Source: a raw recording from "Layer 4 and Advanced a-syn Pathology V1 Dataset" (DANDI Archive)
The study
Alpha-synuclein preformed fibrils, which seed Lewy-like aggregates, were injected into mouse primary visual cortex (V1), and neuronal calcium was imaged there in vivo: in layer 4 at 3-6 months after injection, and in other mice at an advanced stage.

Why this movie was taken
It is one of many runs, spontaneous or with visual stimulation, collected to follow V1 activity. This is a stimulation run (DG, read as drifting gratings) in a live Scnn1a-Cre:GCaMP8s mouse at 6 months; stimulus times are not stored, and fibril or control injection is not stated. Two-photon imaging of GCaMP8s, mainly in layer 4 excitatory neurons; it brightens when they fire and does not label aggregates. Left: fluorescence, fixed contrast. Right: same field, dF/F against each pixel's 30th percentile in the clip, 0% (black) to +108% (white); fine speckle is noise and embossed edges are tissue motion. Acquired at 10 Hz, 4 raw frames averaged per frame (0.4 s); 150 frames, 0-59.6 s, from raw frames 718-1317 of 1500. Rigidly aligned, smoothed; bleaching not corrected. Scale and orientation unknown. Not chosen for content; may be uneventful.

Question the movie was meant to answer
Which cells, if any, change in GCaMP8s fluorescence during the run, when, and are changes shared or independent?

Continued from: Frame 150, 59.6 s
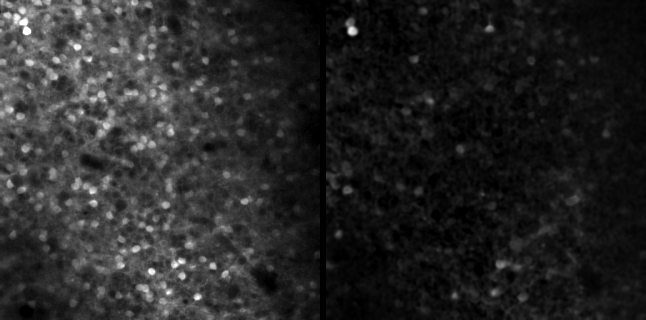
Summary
Layer 4 excitatory neurons in V1 receive thalamic and local excitation, while inhibition, known from other work, keeps firing sparse. Spikes admit calcium, which brightens GCaMP8s; clearance dims it. Here, two kinds of activity overlap. The neuropil, probably dendrites and axons, rises by up to about 14% across the field and subsides, often within about a second. Rises occur near 5.6, 7.2-9.6, 11.6-13.6, 21.2-22.4, 25.6, 27.2-28.0, 31.6-32.0, 35.2, 37.6-41.6, 43.6-44.0, 46.4-49.6, 56.0 and 59.2 s, with deep lulls near 2.8, 18-19, 30.4 and 54 s. Somatic recruitment is broadest at 13.2 s, when about 17 cells stand out together. Meanwhile, individual neurons follow their own courses. Two mid-field cells stay bright at 23.2 s after neuropil falls; an upper-left neuron flares at 32.0 s and fades by 38.0 s; another cell begins at 42.4 s, before a shared event, and outlasts it at 44.8 s. The active set changes between events, although some cells return. The tissue shifts in depth at 21.2-22.8 and 46.0-50.4 s, so amplitudes are least certain there.

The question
The movie answers this partly. Many somata change, and both shared and independent changes occur. Shared activity is best supported at 13.2, 27.6, 31.6 and 39.6 s, when neuropil rises broadly without a depth shift; vessel-like gaps brighten far less than the tissue beside them, so this is not stray light. Three upper-right neurons rise together at 47.2 s, and appeared together at 22.0-22.4 s, but both times the plane had shifted. Independent activity is clearer: one mid-field cell brightens at 10.0 s as neuropil collapses, strong cells persist over baseline neuropil at 23.2 and 44.8 s, and one starts during the lull at 42.4 s. Most cells stay near baseline or change weakly. The rises show no clear rhythm, and a spontaneous run from the same mouse has field-wide rises about as often, so they need not be stimulus-driven. Without stimulus times, no response can be assigned to gratings; with injection unstated and no aggregate label, nothing can be attributed to alpha-synuclein.

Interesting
1. The lower field tends to lead the broad rises (6.4, 30.8, 42.8 and 58.8 s), although the upper left is stronger at 5.6 s. Activity might spread across V1, or retinotopic drive might arrive there first. Confidence is low, because the lead is a frame or less. Test with faster imaging and retinotopic mapping across stimulated and dark runs.

2. The two largest depth shifts coincide with shared rises and with the same trio of cells, yet over the clip neuropil follows movement only weakly. Movement or arousal might sometimes help drive activity, as locomotion increases visual responses in mouse V1 (PMC5030095), or a new plane may simply reveal other cells. Confidence is low. Test with locomotion and pupil recording plus a calcium-insensitive marker.

3. Some neurons decay over several seconds (after 32.8 and 50.4 s), while others fade within one. Tapering spikes seem likely; altered calcium clearance is possible. Confidence is moderate for the difference, low for its cause. Test with cell-attached recording during imaging, then compare fibril- and control-injected mice with aggregates mapped.

